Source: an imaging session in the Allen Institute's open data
# A resting visual cortex keeps falling quiet

While this mouse sat still and watched films, a column of its visual cortex went briefly quiet more than 30 times a minute. Each pause lasted a fifth of a second or less and typically reached every depth recorded. Slow stepping was enough to stop the pauses, and after sustained movement they took half a minute or more to come back in full. The film mattered too: pauses gathered in the scenes that excited a thin band of neurons about 200 to 240 µm down. Meanwhile one neuron in twenty, scattered through the column, signalled whether the mouse was moving far more strongly than the rest did.

## The circuit and the experiment

Primary visual cortex receives signals from the eye by way of the thalamus, mainly in layer 4. Layers 2 and 3, above it, recombine those signals for other cortical areas. Layer 5, below it, also sends output beyond the cortex. Inhibitory neurons are mixed in throughout, and fibres carrying acetylcholine and noradrenaline adjust the circuit to the animal's alertness.

The mouse, a 16-week-old male at the passive opening stage of a learning study, made the calcium indicator jGCaMP8s in excitatory and inhibitory neurons alike. The indicator brightens when a cell fires, and here it was tethered to ribosomes to keep it in cell bodies. A microscope followed 2,823 neurons in eight stacked planes, each 400 µm wide, 9.5 times a second. Activity is given below as percentage change in brightness, or as firing estimated from that brightness.

The planes lay at nominal depths of 47 to 318 µm, so the deepest layers went unseen. The top one held few cells, as layer 1 does. Cell bodies were smallest and most crowded at 241 and 278 µm, then abruptly larger at 318 µm (180 µm² in cross-section against about 127). That looks like layer 4 giving way to layer 5, but the depths are shallow for those layers, so the assignment is a guess.

For 76 minutes the mouse watched films on a screen, head fixed but free to walk on a disc, with no task. It saw 55 films once each and, midway, one 81-second film 20 times in a row. It ran for under 3% of the first 45 minutes and for 22% of the remainder.

The standard result held. Nearly every neuron (99.7%) followed the repeated film better than chance, with a median correlation of 0.32 between single viewings. A typical cell exceeded half its peak response for only 3% of the film. Together the neurons identified the moment on screen to within half a second 94% of the time, where guessing gives 2%.

## The column pauses as a whole

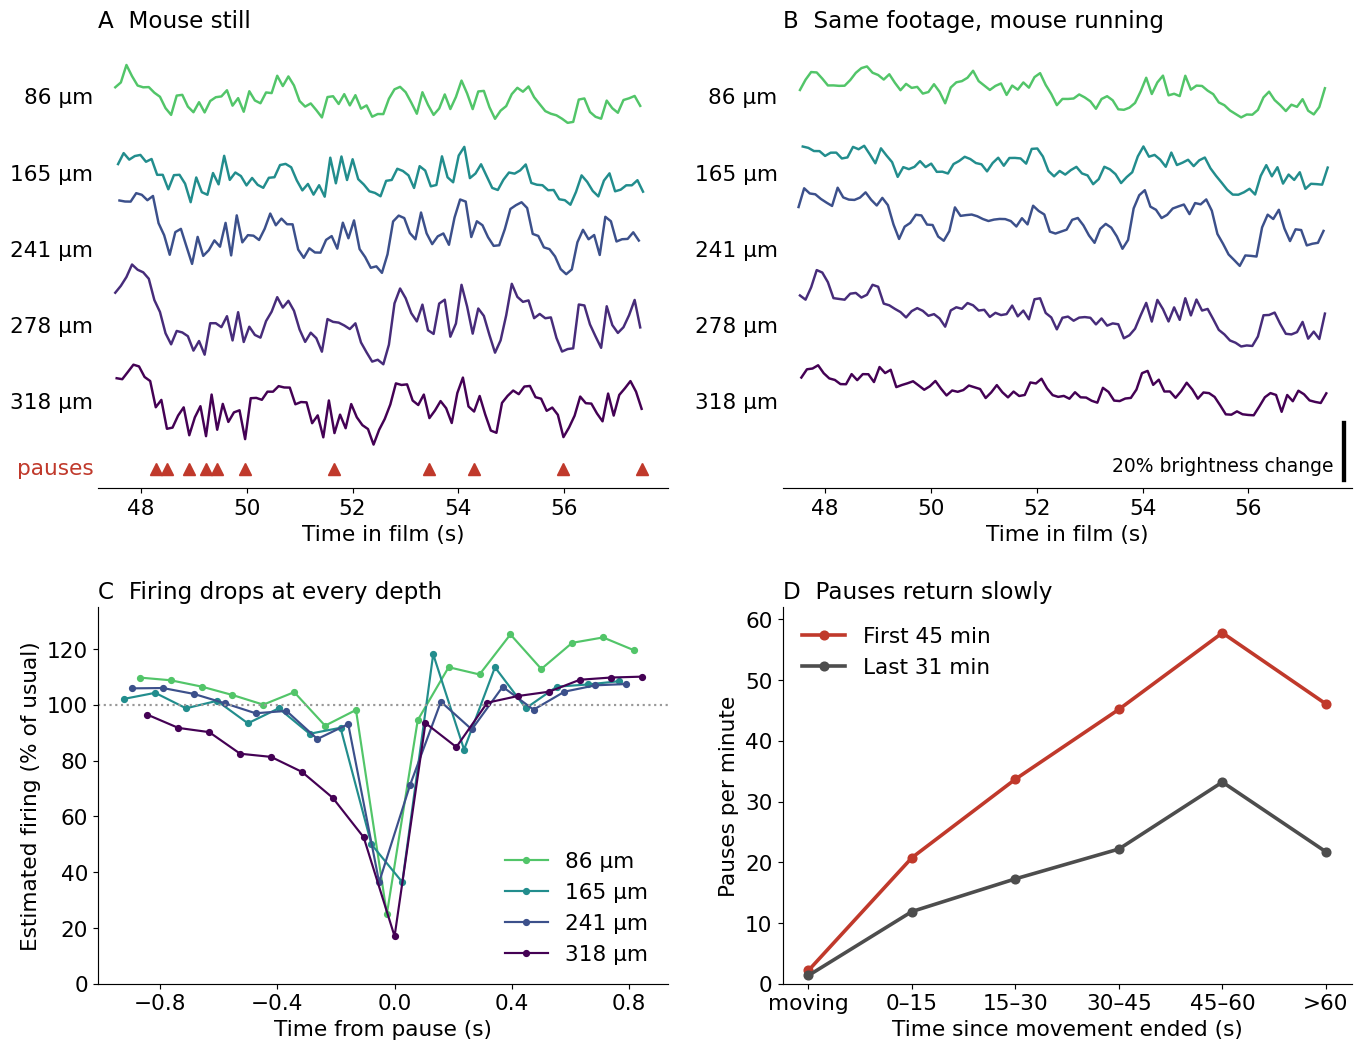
Panels A and B show the average activity at five depths during the same pause-rich ten seconds of film. In the still mouse the traces are cut by sharp notches that line up from top to bottom. Counting a pause whenever the deepest plane dimmed by at least 8 percentage points within 0.2 seconds, the column paused 1,827 times. The median pause was at most 0.2 seconds wide, close to the limit of the recording.

At the bottom of a pause, estimated firing fell to about 17% of its usual level in the two deepest planes and to 25–45% in those above (panel C). Averaged over pauses, 99.7% of neurons dimmed. Pauses often came in short trains: 40% followed the previous one within about half a second, against 27% had they been scattered at random over the same ten seconds.

A jolt of the brain could also dim an image, but it fits poorly. It should move some cells into focus and brighten them, and it should be commonest during running, when pauses were rarest. The dimming also depended on what each cell was doing. At 278 µm an idle cell lost about 3 points, whereas a cell glowing 30% above baseline lost 11. Cell bodies dimmed about twice as much as the surrounding tissue, and stray light from the screen was far too weak to account for the fall.

Other work offers two candidate mechanisms. Resting cortex drops into brief "down states", in which neurons lose their mutual excitation together. Mouse visual cortex also produces bouts of a 3–5 Hz rhythm that visual stimuli can trigger and that reduces responsiveness (Einstein and colleagues, 2017); this rhythm may arise in the loop between thalamus and cortex (Nestvogel and McCormick, 2022). The trains seen here could be that rhythm, but they were irregular, and the imaging was too slow to decide.

## Movement suspends the pauses, and the effect lingers

The column paused 34 times a minute when the mouse was still and about once a minute when it ran. Speed hardly mattered: slow stepping at about 2 cm/s already cut the rate to 2 a minute. Looser and stricter definitions of a pause gave 45 and 11 a minute in stillness but kept the contrast.

The circuit did not switch straight back when the mouse stopped (panel D). It paused 16 times a minute in the first 15 seconds, 26 times a minute in the next 15, and 43 times a minute thereafter. The rate climbed after 15 of the 16 bouts that were followed by a full minute's rest. Longer bouts left a deeper mark. In the first 45 minutes, the rate just after a bout was 10 a minute if it had lasted over ten seconds, but 30 if it had lasted under five.

Once the mouse had taken to running, even its long rests held only about half as many pauses as before, 25 a minute against 47. Repeats 15 to 19 of the film, which were full of running, contained 2 to 11 pauses each. On repeat 20 the mouse sat still and the count rebounded, but only to 33, against 58 to 79 on earlier motionless repeats. The pattern of responses did revert, resembling the first five repeats (correlation 0.35) more than the five just before it (0.29). Nor was the preparation fading, since resting responses stayed within about 5% of their earlier size. Either the running or simply the passage of time could explain the halving.

The lingering effect could come from a chemical arousal signal that builds during movement and clears slowly. Acetylcholine fibres in visual cortex are known to report whether a mouse is moving better than how fast (Yogesh and Keller, 2024), which matches the indifference to speed. Neither transmitters nor pupil size were available here, so arousal is an inference.

## The film influences when pauses come, and pauses blur the film

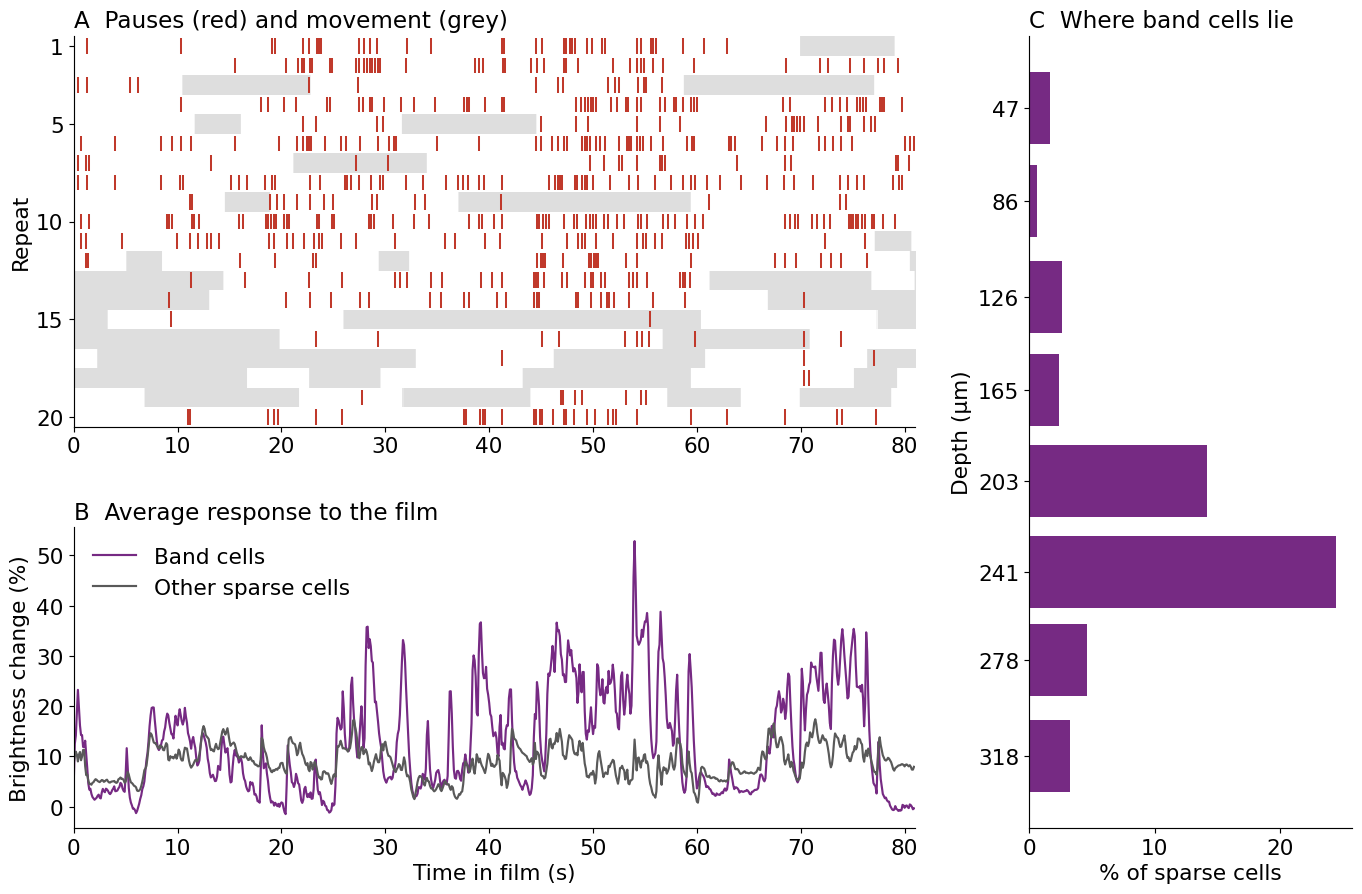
Pauses returned to the same scenes (panel A). In the still mouse, one 16-second passage drew 59 pauses a minute, while a six-second passage near the start drew 4. Their distribution over the film agreed between alternate repeats with a correlation of 0.62, where chance rarely exceeded 0.29. One instant, 54 seconds in, brought a pause on 14 of the 20 viewings. Most other pauses wandered in time, so a scene usually raised the odds without fixing the moment.

During long rest, meaning more than 30 seconds after any bout of movement, 30% of half-second intervals contained a pause. For identical footage, the gap cost a neuron 24% of its response to its favourite moments. A random set of 100 neurons then placed the moment in the film correctly 67% of the time, against 79% without a pause.

The picture was degraded but survived: the full population still scored 89% in intervals containing a pause. Presumably enough cells fire just before and after the gap to carry the scene across it.

## A thin band of cells favours the scenes that bring pauses

The planes at 203 and 241 µm responded to the films differently from the planes on either side. The difference was graded, and strongest in 220 neurons that rose and fell together, called band cells here (panels B and C). Among the ordinary, sparsely firing neurons they made up 14% at 203 µm and 24% at 241 µm, but only 5% at 278 µm and under 3% at each depth above the band. No such group emerged when depths were assigned to cells at random.

The allegiance was stable. How closely a cell followed the band during the first set of once-shown films predicted how closely it did so during the second set, with a correlation of 0.92. Band cells were also unusually dependable on the repeated film, with a correlation between viewings of 0.47 against 0.30 for other sparse cells.

Their favourite scenes were the ones in which the resting column paused. From the quarter of the film that excited them least to the quarter that excited them most, the pause rate rose from 22 to 54 a minute. The pauses did not create this preference, because it was measured on the running repeats, when they were nearly absent. Band activity predicted pauses better than overall activity did (correlations of 0.55 and 0.37). In the once-shown films the link was weaker, at 0.24.

The films themselves were not available, but a faint leak of screen light gave a rough record of their brightness. Band cells were most active when that brightness fluctuated rapidly (correlation 0.50 in the repeated film, about 0.2 in the others), and cared little about its level. My guess is that they lie at the top of the thalamic input zone and prefer fast motion or flicker. In a resting animal, each volley of such input might be followed by a collapse of activity. Whether band cells help cause the pauses or merely share their trigger is unknown.

## One neuron in twenty closely tracks movement

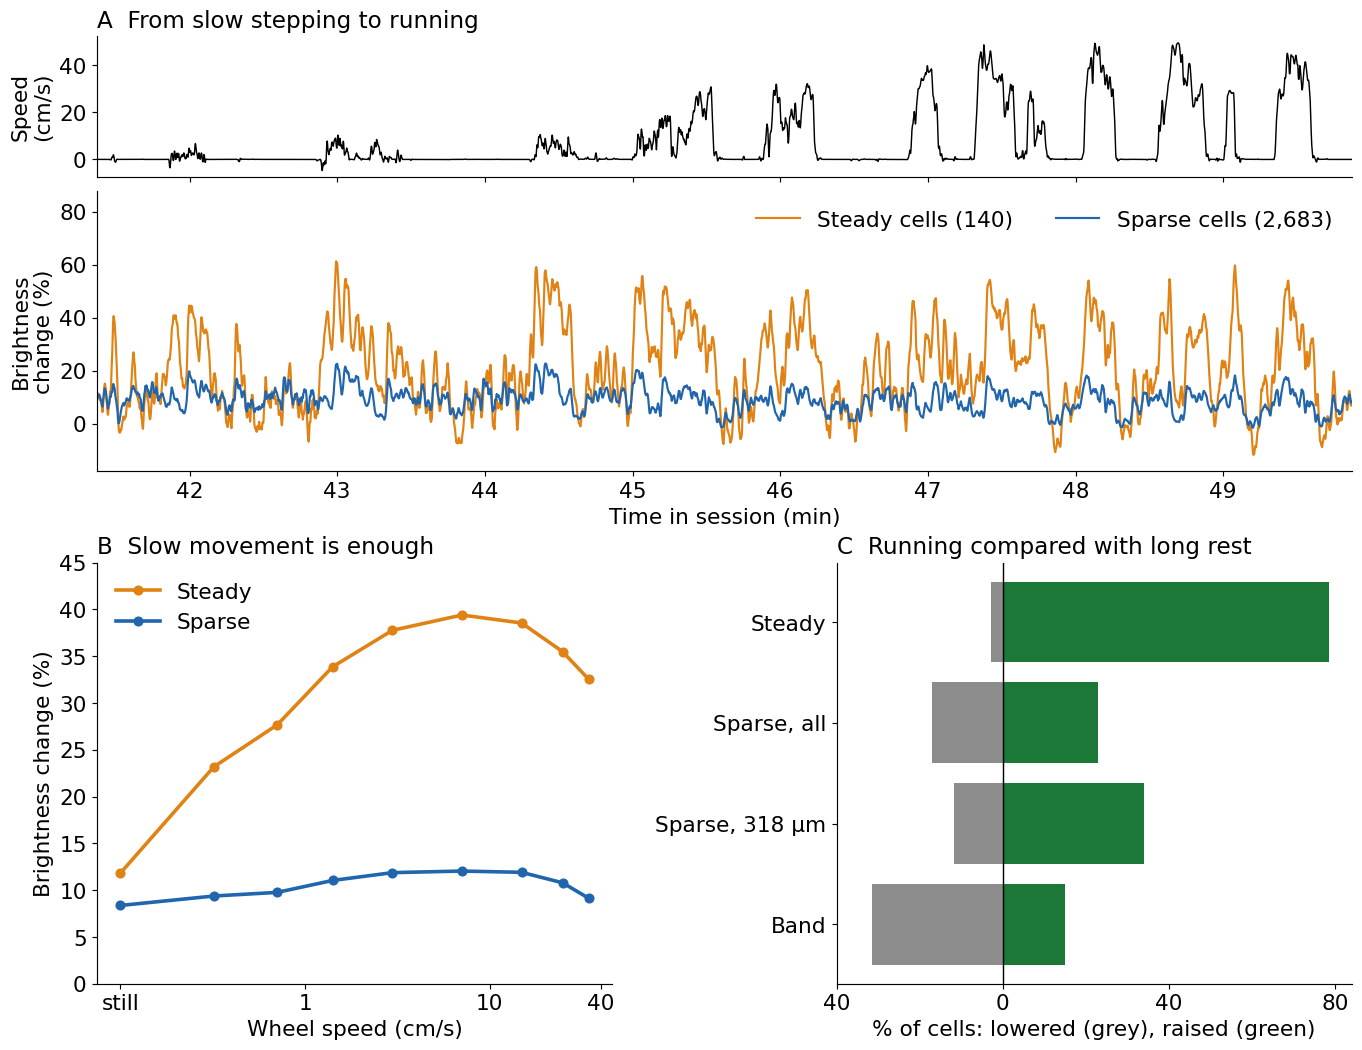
Most neurons were sparse, with rare, large surges on a quiet background. A separate group of 140, or 5%, fluctuated continuously around a sustained level. These steady cells made up 23% of the top plane, 3–5% of the middle planes and 9% of the deepest. They followed the film as reliably as their neighbours but less selectively, staying above half their peak for 17% of it.

Movement drove them hard (panels A and B). Running raised estimated firing significantly in 79% of them and lowered it in 3%, and the group's firing rose 2.2-fold. Their brightness stood 12% above baseline in stillness, 34% at a mere 1–2 cm/s and 39% at 5–10 cm/s, easing to 32% at a sprint. Movement did not simply make them look steady, since 127 of the 140 could be recognised from still periods alone.

They also varied together. With the average film response set aside, two steady cells correlated at 0.33, against 0.03 for two sparse cells. Even in long rest they correlated at 0.20. The column's strongest shared fluctuation, which tended to follow movement, accounted for only 5% of all variation between viewings, yet steady cells supplied 78 of its 100 strongest participants. Across the population generally, shared variation depended more on taste than on distance. It rose from 0.02 between cells with opposed film responses to 0.10 between cells with similar ones, and fell only modestly across the field.

The steady cells are probably inhibitory. All three main inhibitory classes, known as VIP, somatostatin and parvalbumin cells, become more active when a mouse runs during visual stimulation (Pakan and colleagues, 2016). Their sizes hint at a mixture. At 86–165 µm they were smaller than their neighbours (108 against 138 µm²), as VIP cells tend to be. At 241–278 µm they were larger (168 against 127 µm²). No molecular label confirms any of this.

If they are inhibitory, they say something about the pauses. All 140 dimmed during pauses, and the deep ones fell to 16% of their usual firing. A pause therefore looks more like a general loss of drive than like sustained inhibition, although a very brief inhibitory volley could have been missed. Steady cells also returned to their resting level within about five seconds of a stop, so their firing is unlikely to be what holds pauses off for half a minute.

## Running changes which sparse cells respond

Running is often described as turning up the gain of visual cortex. Here, for identical footage, sparse cells fired only about a tenth more during running than during long rest. The small average hid opposing changes: about a quarter of cells were significantly raised and 17% lowered, where chance gives 2.5% each (panel C). The deepest plane leaned upward, with 34% raised and 12% lowered. Band cells leaned downward, with 15% raised and 31% lowered. Each cell's change predicted its change during the later films with a correlation of 0.77.

Speed mattered here. In the repeated film, sparse cells gained about 20% below 15 cm/s but nothing above 20 cm/s, a pace reached only late in the session. Band cells gained 12% during slow stepping and lost 25% in fast running.

The familiar gain did appear at each cell's favourite moments. Judged from rest and running alike, these drew about 40% more firing during running. But moments favoured at rest gained nothing on average, whereas those favoured during running gained about 75%. Such mixed effects could arise if arousal adds both excitation and inhibition in varying proportions, or if the eyes shift during running. The film also became a little easier to read, with 100 neurons scoring 80% against 75%. Fewer pauses probably explain much of that, because pause-free rest already gave 79%.

The size of the average effect is less secure. In the later films, where footage could not be matched, it was about 25%. Sparse cells also fired 19% less just after movement than in long rest, so against that baseline running appeared to add 35%. Quiet cells were about 2% dimmer during and just after movement. That could reflect lower background firing, but widened blood vessels are known to absorb light in such recordings (Yogesh and colleagues, 2025). If all the dimming were optical, the dip after movement would largely vanish and running would raise about 40% of sparse cells and lower only 9%. Steady cells would still gain a great deal, and band cells would barely change.

## A few cells are most active when the rest are idle

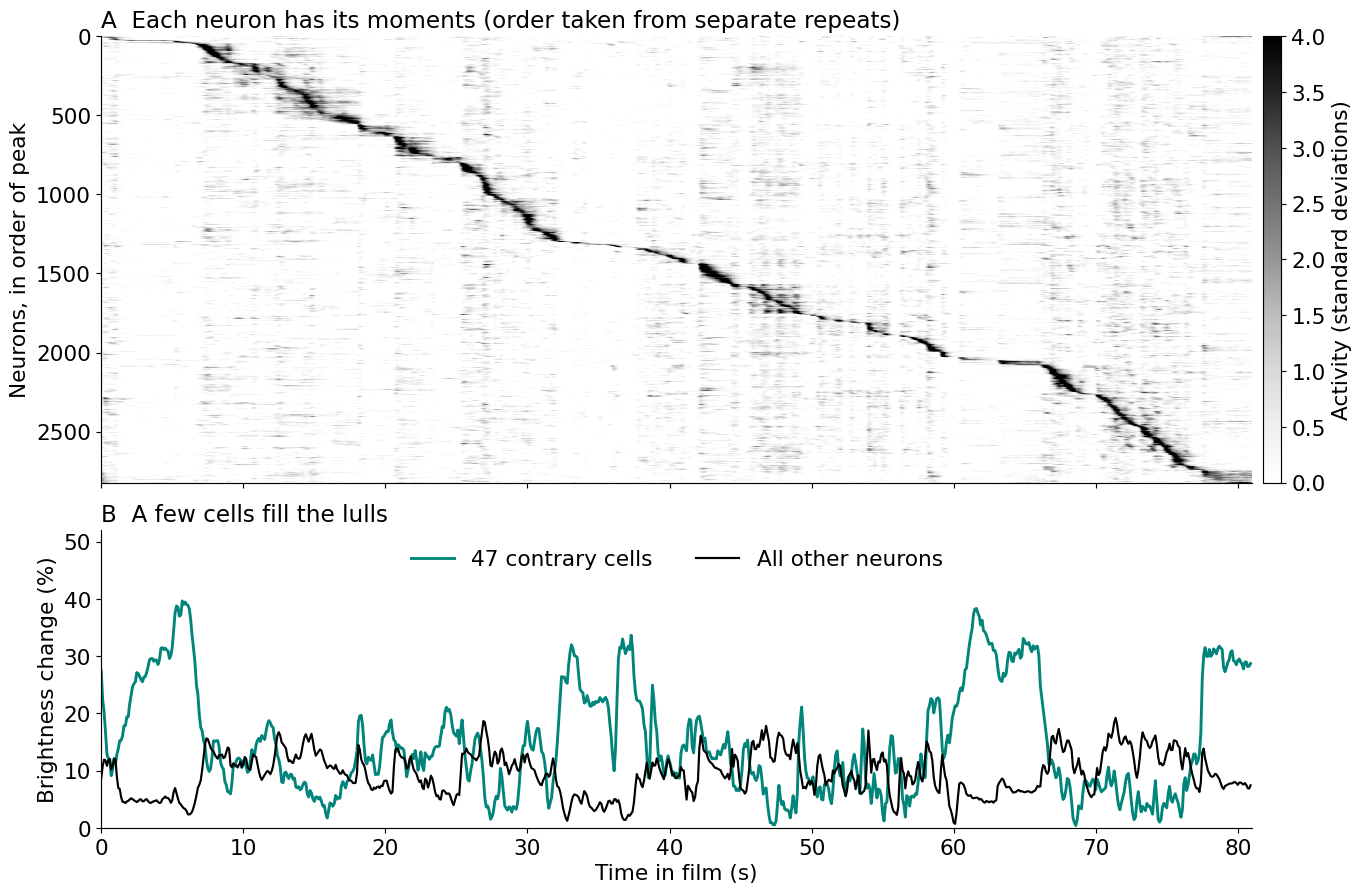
The neurons' preferred moments cover the film unevenly, leaving lulls of several seconds in which few cells peak (panel A). These lulls are much longer than pauses, and 47 neurons, or 1.7%, filled them (panel B). These contrary cells stood 25% above baseline in the population's quietest quarter of the film and 9% in its busiest.

That many cells could oppose the crowd in any one film by accident, so the evidence that matters comes from elsewhere. During the once-shown films, 55% of contrary cells still ran against the population, compared with 1% of other neurons. In the few seconds before the first film began, they stood 25% above baseline, higher than their average of 15% during films. Other neurons did the reverse, going from 1% to 9%. The same contrast returned after the last film ended. As a group, then, contrary cells appear to be suppressed by what excites their neighbours.

Half of them lay in the two deepest planes, which held a quarter of all neurons, and running excited two thirds of them. VIP cells are known to be suppressed by high contrast and active during running (Millman and colleagues, 2020). But only a handful of contrary cells were of the steady kind, so many may be excitatory neurons that the active network inhibits and the lulls release.

## What this column suggests

This is one patch of cortex in one mouse on one day. Within it, stillness was not a single condition. A column that had been at rest for five seconds and one that had been at rest for a minute received the same film differently, and the second paused nearly three times as often. Movement seems to act on two clocks: a fast one, visible in the steady cells, and a slow one that keeps pauses scarce well after a long bout has ended. Recording voltage in the thalamus and cortex together would show where the pauses begin.

